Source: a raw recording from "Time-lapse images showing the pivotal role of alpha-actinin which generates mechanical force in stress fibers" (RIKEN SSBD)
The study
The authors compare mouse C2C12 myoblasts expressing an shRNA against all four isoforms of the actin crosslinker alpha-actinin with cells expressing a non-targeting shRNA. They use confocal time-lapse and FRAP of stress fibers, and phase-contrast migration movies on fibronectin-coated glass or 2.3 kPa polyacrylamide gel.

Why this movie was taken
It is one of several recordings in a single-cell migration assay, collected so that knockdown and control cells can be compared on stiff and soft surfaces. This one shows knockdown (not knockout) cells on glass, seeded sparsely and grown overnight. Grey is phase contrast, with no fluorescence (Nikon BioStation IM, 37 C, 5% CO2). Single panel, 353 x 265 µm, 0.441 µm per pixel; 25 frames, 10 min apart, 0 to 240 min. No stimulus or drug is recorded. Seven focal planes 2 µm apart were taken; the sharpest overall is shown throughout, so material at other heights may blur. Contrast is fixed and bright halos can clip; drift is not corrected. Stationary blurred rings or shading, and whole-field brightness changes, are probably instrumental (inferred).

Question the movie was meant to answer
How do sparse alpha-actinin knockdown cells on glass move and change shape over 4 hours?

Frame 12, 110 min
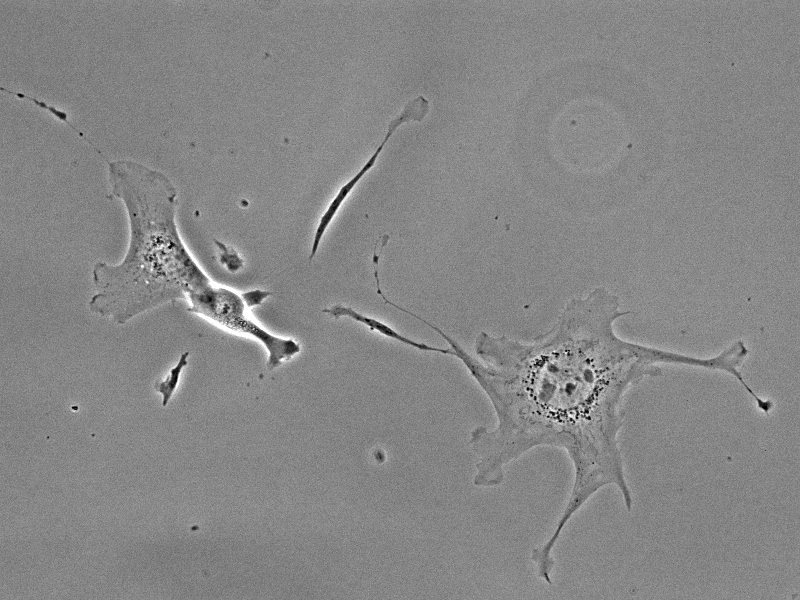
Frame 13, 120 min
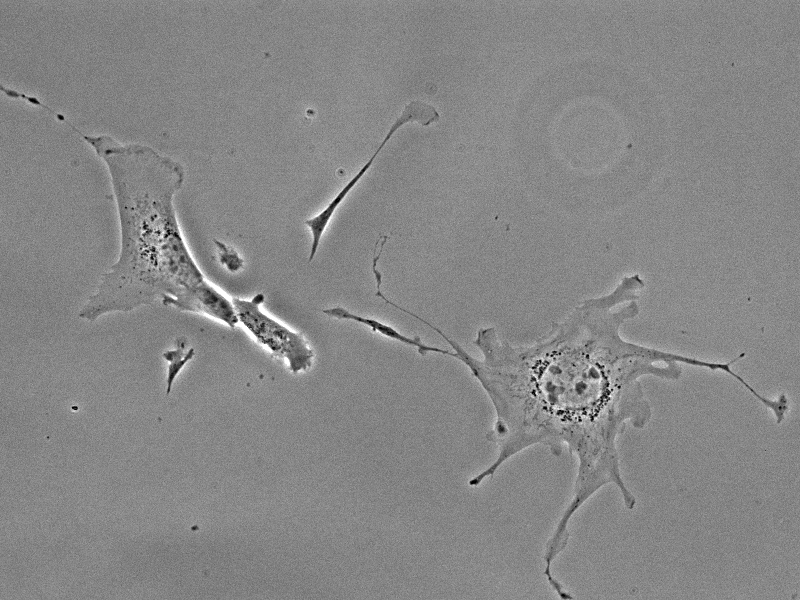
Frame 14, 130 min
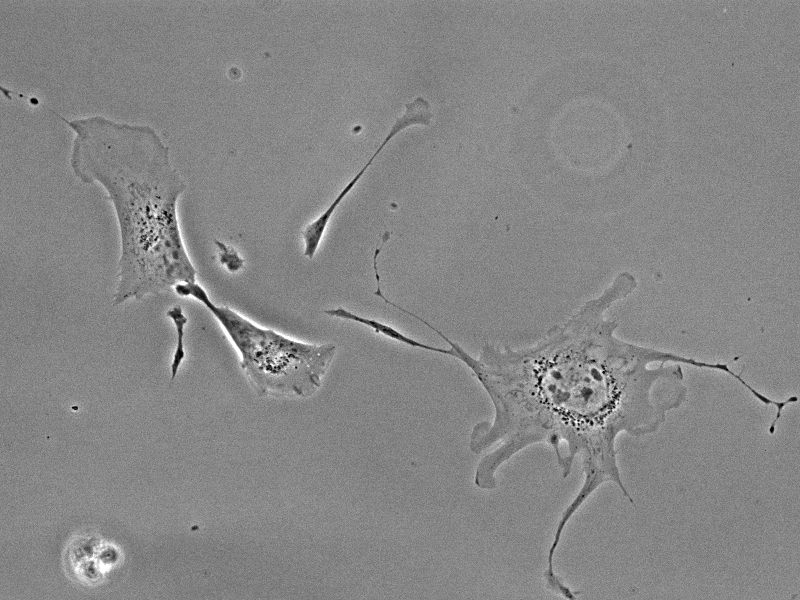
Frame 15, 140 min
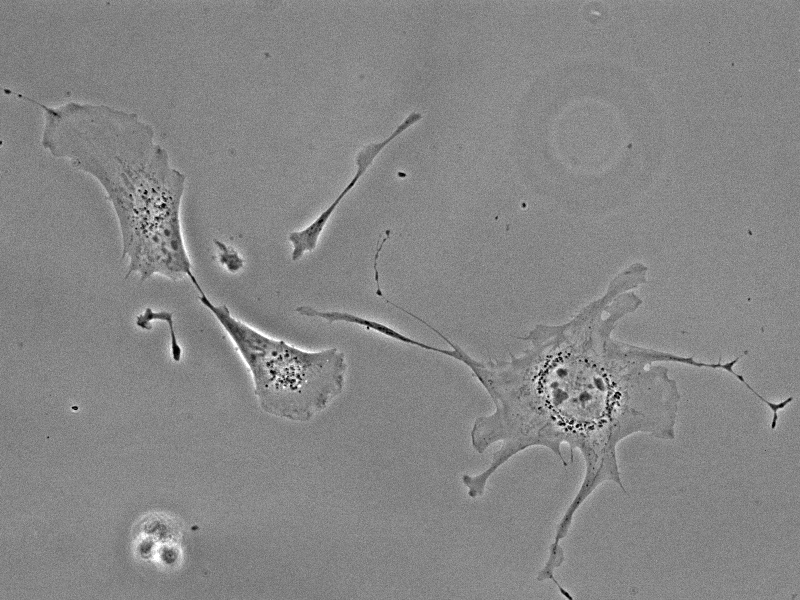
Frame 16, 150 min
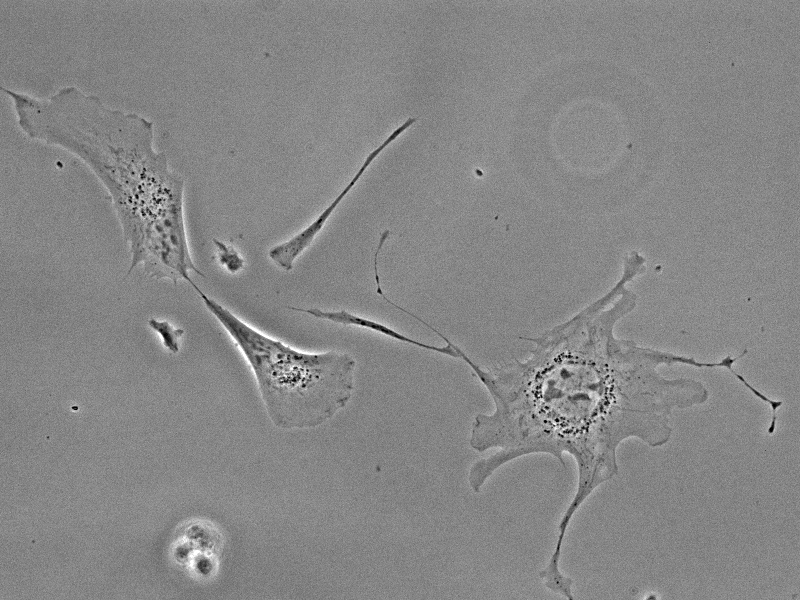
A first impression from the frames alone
An anucleate fragment reverses polarity and then crawls toward the site of its former cell body. At 110-130 min the fragment's old distal tip is fanned and its severed end is tapered or small. Around 140-150 min this flips: the far tip becomes a thin tail and the severed end a broad front that persists to 240 min. Between 100 and 240 min the severed end gains very roughly 25 µm toward the former body, while the far tip draws in less. A nucleus is therefore not needed for front-rear switching here. Anucleate cytoplasts can migrate in other systems (established), but a spontaneous reversal in a fragment made by division would be unusual. Elastic recoil of an anchored strip is less likely, because the broad end keeps remodelling.

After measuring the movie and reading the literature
A nucleus-free cell scrap swaps its leading end
In one recorded cell division, one of three strips of cell left behind first spread at its far tip and then, within about 20 minutes, became broad at its torn end instead, but it soon stalled and turned aside rather than continuing to where its parent had been.

What is missing comes first. There is one division in six movies, no control division, no marker for actin, myosin or DNA, and the likely source paper, PMC9958379, could not be opened. Cause, dependence on alpha-actinin and frequency are untested.

A knockdown myoblast with long processes divides and leaves three detached strips on the glass. The upper one is attached at 90 min and free at 100 min. No nucleus-like body is visible in it; that it lacks a nucleus is inferred.

The change of ends is seen in this fragment, 1 of 3. At 110-120 min the far tip carries a thin fan while the torn end tapers. At 130 min both are broad. By 140 min the far end has narrowed to 2.7 um and the torn end is 5.2 um wide, an order that lasts to 240 min. The early contrast is threshold-dependent, because the fan is faint; it is clear by eye. The area centroid shifts about 28 um toward the torn end between 130 and 150 min. Choosing one focal plane could dim a faint fan, but it would not produce a crisp far rod and a remodelling torn end in the same frames. One fixed speck shows no drift; a second was unstable, possibly because debris crossed it.

'Crawls toward its former cell body' did not hold. The torn end moves about 26 um in all, but only about 15 um along the axis, and most of that is a taper put out in the first ten minutes. Its distance to the former body centre falls from 38 to 17 um by 150 min, then rises to 33. It draws back about 7 um after 190 min, and the far tip briefly re-extends at 220. Only the centroid stays nearer than it began.

The simplest account is a small bipolar piece of cytoplasm whose two protrusions compete, the torn end coming to dominate as the far one collapses. Retraction of the far end, pushing cytoplasm across, is a serious rival and probably contributes. A strand to a neighbouring fragment appears only at 170 min, after the switch.

A second fragment of this division spread at its torn end, met a daughter and looked absorbed; the third made no lasting front. Strands in two other knockdown movies beaded or shortened. The behaviour is therefore not general.

The nearest paper opened, PMC7500557, states that polarity and flat-surface migration do not need a nucleus; severing at division is also known. What remains is a single natural example, which I score as a modest new case of a known kind.

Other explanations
1. Retraction of the far end with cytoplasm pushed to the other end (about 0.25 as main cause). For: far tip collapses as the torn end widens, area nearly conserved at 130-150 min; later far tip is a straight rod. Against: the torn end goes beyond its cut position and keeps remodelling. Not separable without force or actin data.
2. Directed attraction to daughters or former body (about 0.05). For: another fragment's torn end met a daughter. Against: distance to the former centre falls to 17 um then rises to 33; with only two ends, one choice is almost no evidence.
3. Pull through a thin strand to the lower fragment or daughter: unlikely. The strand is seen from 170 min, after the switch; an invisible earlier one is not excluded.
4. Focus, drift or segmentation artefact: unlikely. One overall sharpest plane of seven is shown, so a change of plane could fade a faint fan; but the far tip is crisp afterwards, 140 min shows a part-collapsed fan, and the torn end is visible in the same frames.
5. Hidden nuclear material: unlikely, not excluded.
6. Alpha-actinin-specific effect: cannot tell; no control division.

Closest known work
Nearest opened: PMC7500557, which states from Graham 2018 and Goldman 1973 that the nucleus is dispensable for polarisation and 1D/2D migration. Same: nucleus-free cytoplasm polarises on flat surfaces. Differs: enucleated whole cytoplasts. What is left as new: one end switch in one fragment severed naturally at division.
PMC12341899 (opened): enucleated Amoeba proteus keep their migration patterns; cites fibroblast and endothelial cytoplasts that polarise and migrate on flat surfaces. Differs: microsurgery, amoebae.
PMC7614879 (opened): Ras-activated cells sever retraction fibres in mitotic rounding, and daughters fail to reoccupy the mother's footprint. Same: severing at division. Differs: the passages read do not follow severed pieces as motile bodies.
PMC4552846 (abstract only): needle-cut nucleus-free fragments of Dictyostelium, and fragments of leukocytes, bleb.
PMC2645504 (abstract only): model linking spontaneous movement and cytofission.
PMC5839770 (believed to be the Graham paper) was not available. Classic fibroblast and keratocyte fragment work is recalled, not checked.

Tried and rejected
The first masks captured halos or background; their widths and lengths were discarded. The straight-axis kymograph, the test the first reader asked for, loses the torn end after about 185 min because it bends off the axis; path-length end measurements replaced it. The 170 min values include the neighbour strand and were excluded. Not run: the same width measurement on the other two fragments and on strands in other movies, which were judged by eye. Cannot be run here: actin, myosin, centrosome or DNA imaging, faster sampling, more divisions, control divisions. Ten searches found no report of spontaneous reversal in a fragment left by division; they cover open papers, titles and abstracts only.

